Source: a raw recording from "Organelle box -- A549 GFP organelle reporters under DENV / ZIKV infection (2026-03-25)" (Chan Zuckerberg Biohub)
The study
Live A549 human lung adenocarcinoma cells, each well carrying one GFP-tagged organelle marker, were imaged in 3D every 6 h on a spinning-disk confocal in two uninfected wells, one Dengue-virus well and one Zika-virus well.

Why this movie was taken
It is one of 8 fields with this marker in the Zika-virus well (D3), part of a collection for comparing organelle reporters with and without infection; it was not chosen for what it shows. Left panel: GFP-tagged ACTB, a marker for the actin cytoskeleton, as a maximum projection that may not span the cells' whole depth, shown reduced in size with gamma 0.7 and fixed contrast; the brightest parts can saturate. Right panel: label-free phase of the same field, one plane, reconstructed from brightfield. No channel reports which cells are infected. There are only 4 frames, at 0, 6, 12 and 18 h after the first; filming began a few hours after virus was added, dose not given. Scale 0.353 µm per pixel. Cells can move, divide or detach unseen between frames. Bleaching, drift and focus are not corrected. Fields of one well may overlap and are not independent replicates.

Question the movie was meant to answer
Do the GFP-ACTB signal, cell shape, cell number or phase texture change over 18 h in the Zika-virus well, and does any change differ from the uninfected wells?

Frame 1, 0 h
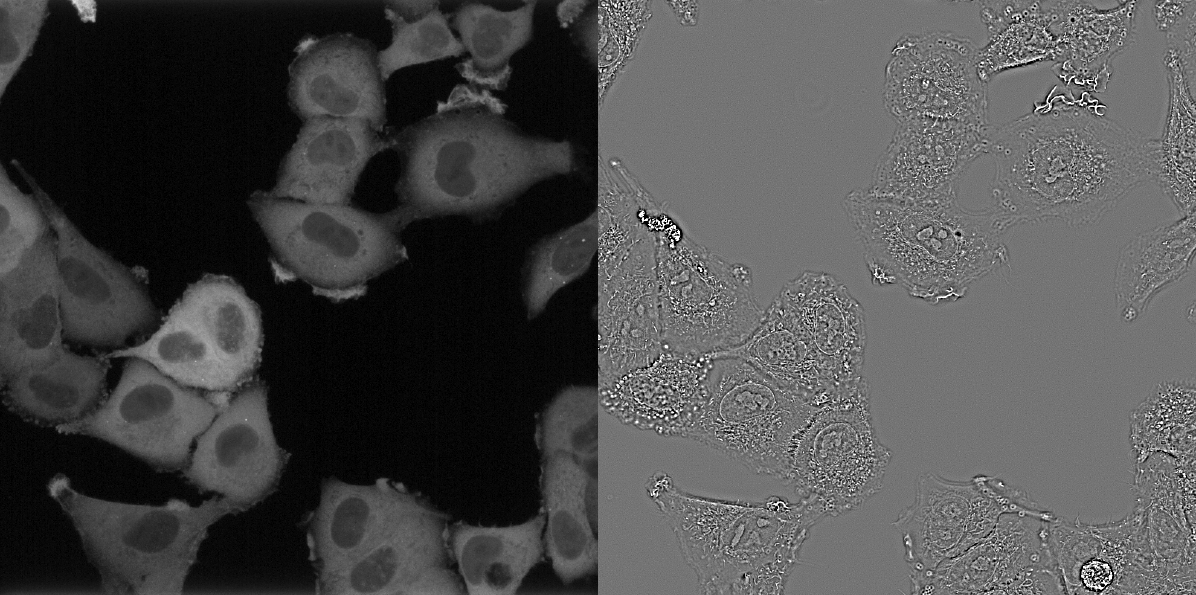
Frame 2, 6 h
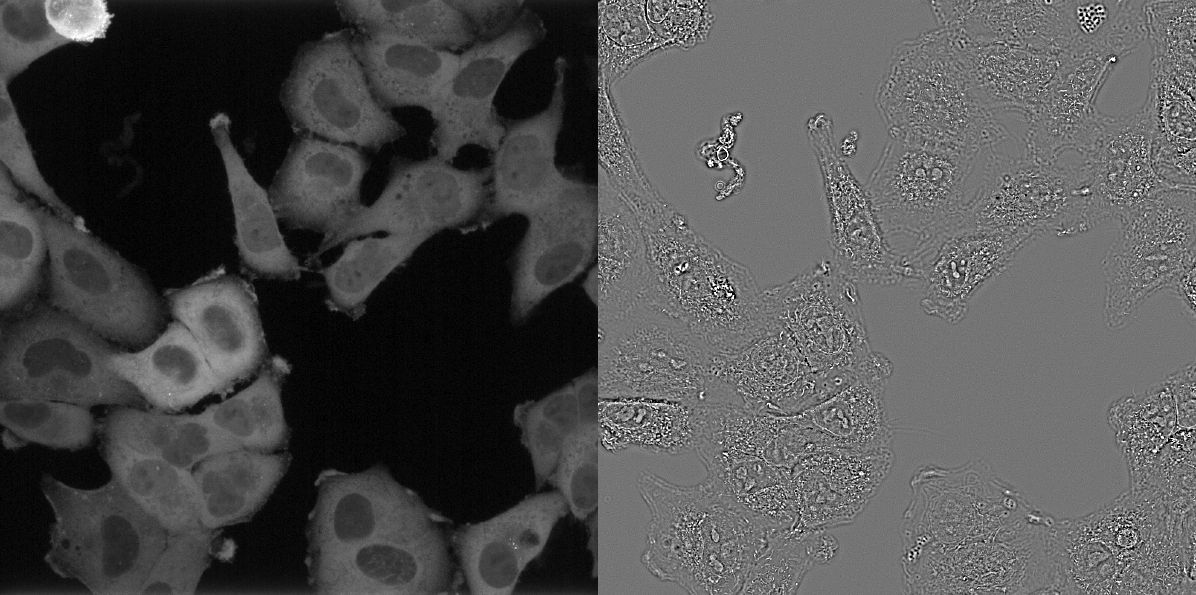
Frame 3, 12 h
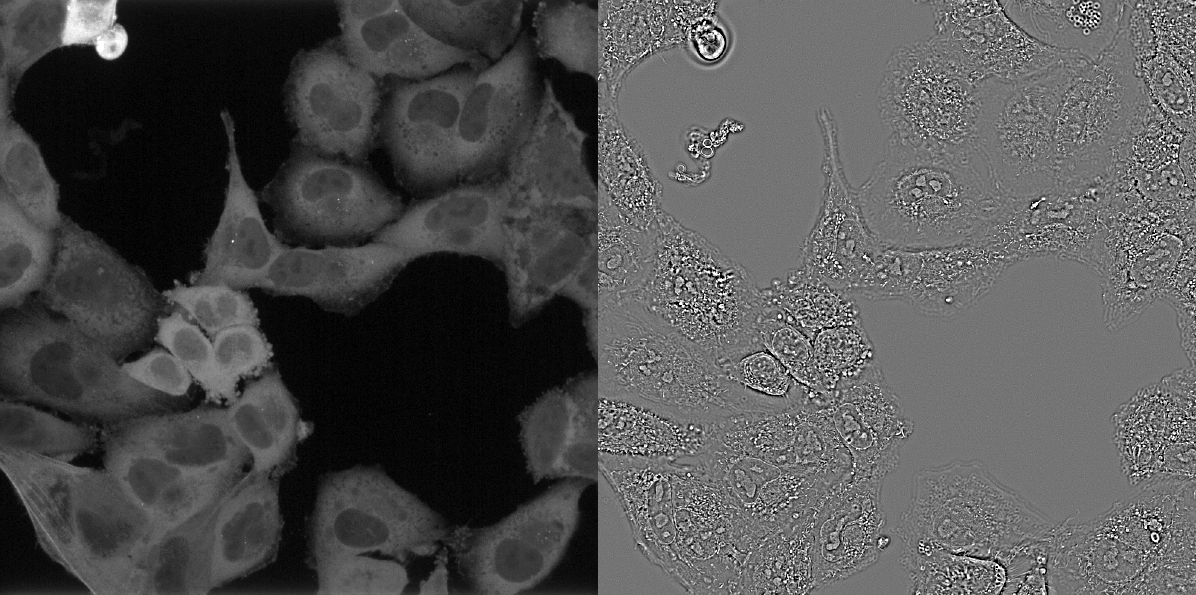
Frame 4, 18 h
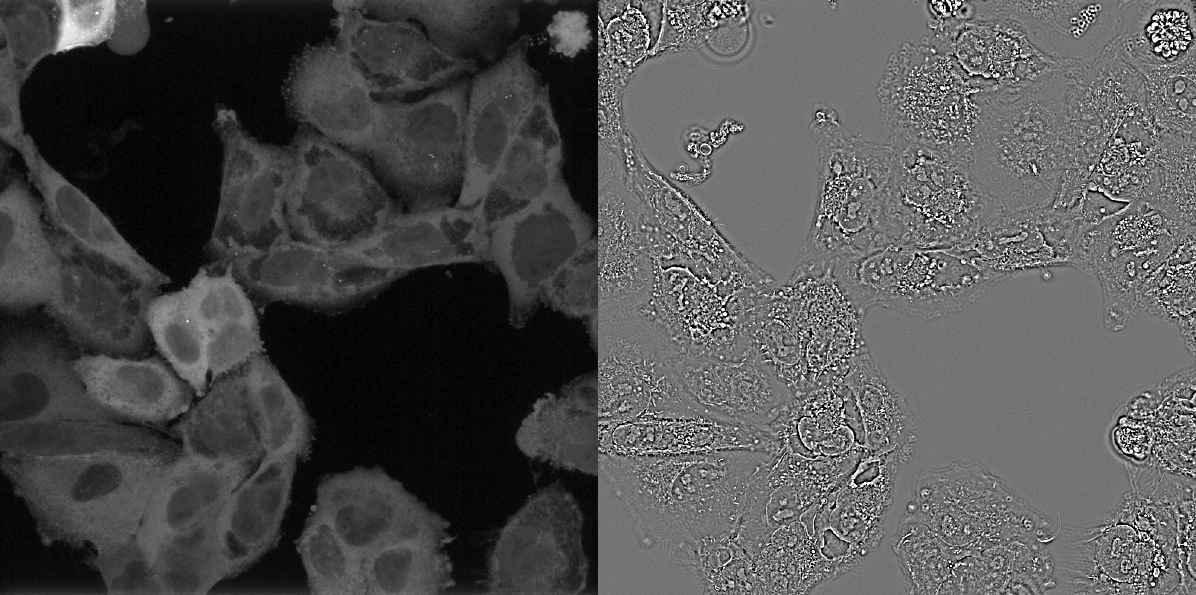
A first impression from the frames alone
Ragged perinuclear territories exclude GFP-ACTB, probably as deep voids. Seen: sharp, scalloped actin-poor areas lie beside or partly around nuclei, absent at 6 h, in a few cells at 12 h and in many at 18 h, with coarser phase granules. The notes report them in two other Zika fields and not in three uninfected ones. Inference: a maximum projection would show bright actin at any sampled depth, so the voids must run through most of the imaged depth, or the stack misses the cortex. That suggests a bulky membrane compartment displacing cytosol rather than loss of a few filaments. Known: Zika virus remodels ER into perinuclear factories. Lipid, lysosomal or stress vacuolation remains possible.

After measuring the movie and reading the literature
Actin-poor voids appear in Zika-exposed lung cells
By 18 hours, ragged pockets with about a third to a half of the nearby actin signal (4 cells measured) were seen in 11 of 12 image tiles from one Zika well and 0 of 8 from uninfected wells; their content is untested, but swollen or massed internal membranes, a known kind of Zika damage, fit best.

First, what could not be tested: no z-stack, organelle marker, viral antigen or soluble GFP was available, and each virus has one well. The content and cause of the pockets are therefore inferred.

What is seen is clear. A549 cells carrying GFP-actin normally show a diffuse cytoplasmic glow and a dimmer nucleus. In the Zika field, ragged pockets open beside or partly around the nucleus, faintly in a few cells at 12 h and plainly in many at 18 h. In four cells picked by hand, pocket signal was 0.34-0.51 of nearby cytoplasm; the nucleus was 0.62-0.86.

I scored shuffled, rotated tiles without labels, having already seen most of the fields. At 18 h pockets were present in 11 of 12 Zika tiles (three fields, one well), 3 of 4 Dengue tiles and 0 of 8 uninfected tiles (two fields, two wells). At 12 h they were in 5 of 12, 0 of 4 and 0 of 8. Against a Zika-specific reading, the Dengue field had 4 positive cells, as many as ZIKV_6. An automatic detector gave no separation, 9-15 per mil in Zika and 16-17 in controls, but it marked cell borders and missed visible pockets. Total cells were not counted.

A maximum projection cannot darken a region with bright actin in a sampled plane, so the pockets are actin-poor through most of the sampled depth. It could mislead if the stack missed the cortex. Undoing the gamma leaves the contrast.

The first reading linked pockets with coarse granules. Median phase SD was 35 in pockets, 30 in cytoplasm and 63 in juxtanuclear granular zones, with pockets and cytoplasm overlapping. Some pockets look smooth with a sharp rim. This leans towards swollen ER rather than the viral factory itself, weakly: one phase plane, few chosen regions. The granular zones kept full GFP in two cells and 0.63-0.69 of cytoplasm in two, so a separate actin-retaining compartment is not established. Endolysosomal or lipid swelling remains possible.

The record has no paper. The nearest opened work is a review describing ER-derived vacuoles in Zika infection, followed by perinuclear ER clusters in Zika and Dengue infection and asymmetric clusters in A549. One actin study reports gathering near the nucleus instead. I found no report of GFP-actin voids in searches of open titles and abstracts. What is left as new is a live actin view of a known kind of damage. Z-stacks with ER and viral antigen staining would decide the content.

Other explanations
1. The viral replication compartment or dense convoluted ER itself fills the void (about 25%). For: perinuclear place, timing, published ER clustering. Against: the densest granules lie outside the voids and several voids are multi-lobed. This evidence is weak, because a dense ER mass may look smooth in one phase plane. 2. Endolysosomes, macropinosomes or lipid (about 15%). For: round vesicles in DENV_4 and one ZIKV_6 cell. Against: ragged, confluent outlines. 3. Thin cytoplasm, gaps or cell overlap (about 6%). For: these regions also go dark and fooled the detector. Against: voids lie inside cells with bright cytoplasm on both sides. 4. Projection, focus, stack-position or well effect, or general stress (about 4% as sole cause). A maximum projection hides voids covered by bright cytoplasm and so under-counts them; it cannot darken a region that has bright actin in a sampled plane. It could create apparent voids if the stack misses the actin above or below, or if cells flatten or round. Gamma is not the cause, since ratios were computed after undoing it; size reduction and saturation do not create dark patches this large. Against: unaffected neighbours in the same frames. 5. Selective loss of actin rather than displacement: included in the uncertainty above, not separable without soluble GFP.

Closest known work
Nearest opened: PMC6971992 (selected passages), a review citing Monel et al. 2017 (EMBO J, not opened) for extensive ER-derived vacuoles in Zika-infected cells by time-lapse and EM. Same: cytoplasmic vacuoles in live infected cells. Differs: no actin exclusion in the passages read. PMC10754076 (opened): Zika concentrates ER into perinuclear compartments in HeLa, rising from 16 hpi, and Dengue replicates in them too. Same: place, approximate timing, merging clusters. Differs: ER label, no actin exclusion in the passages read. PMC13288479 (opened): asymmetric West Nile and Zika vesicle clusters in A549. Same: cell line, juxtanuclear asymmetry. Differs: fixed staining, vimentin cage. PMC10766649 (opened): F-actin gathers near the nucleus in Zika infection, with another cited study seeing no clear actin change; differs from exclusion. PMC11891074 (opened): review of cytoskeletal cages. Abstracts only: PMC9555206 and PMC7697661, Zika-induced vacuoles in neural progenitors; PMC7708840, ER tubular matrices. What is left as new: only the live GFP-actin view of the voids in A549.

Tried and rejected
Automatic void detection by local intensity ratio came out against separation: 15.3, 8.9 and 11.7 per mil in Zika, 16.2 and 16.8 in controls, 9.3 in Dengue at 18 h. It marked cell borders and thin margins and missed obvious voids, so it failed its positive control and is not evidence of absence. An earlier version returned no output. First point samples were partly misplaced and were replaced by regions picked on a grid. The blank region in a check had a mean of 14.7 and may not be clean background, so no void-to-background claim is made from it. A Fisher test on tiles is not used because tiles within a well are not independent. ZIKV_8, uninfected1_5 and DENV_3 could not be opened.

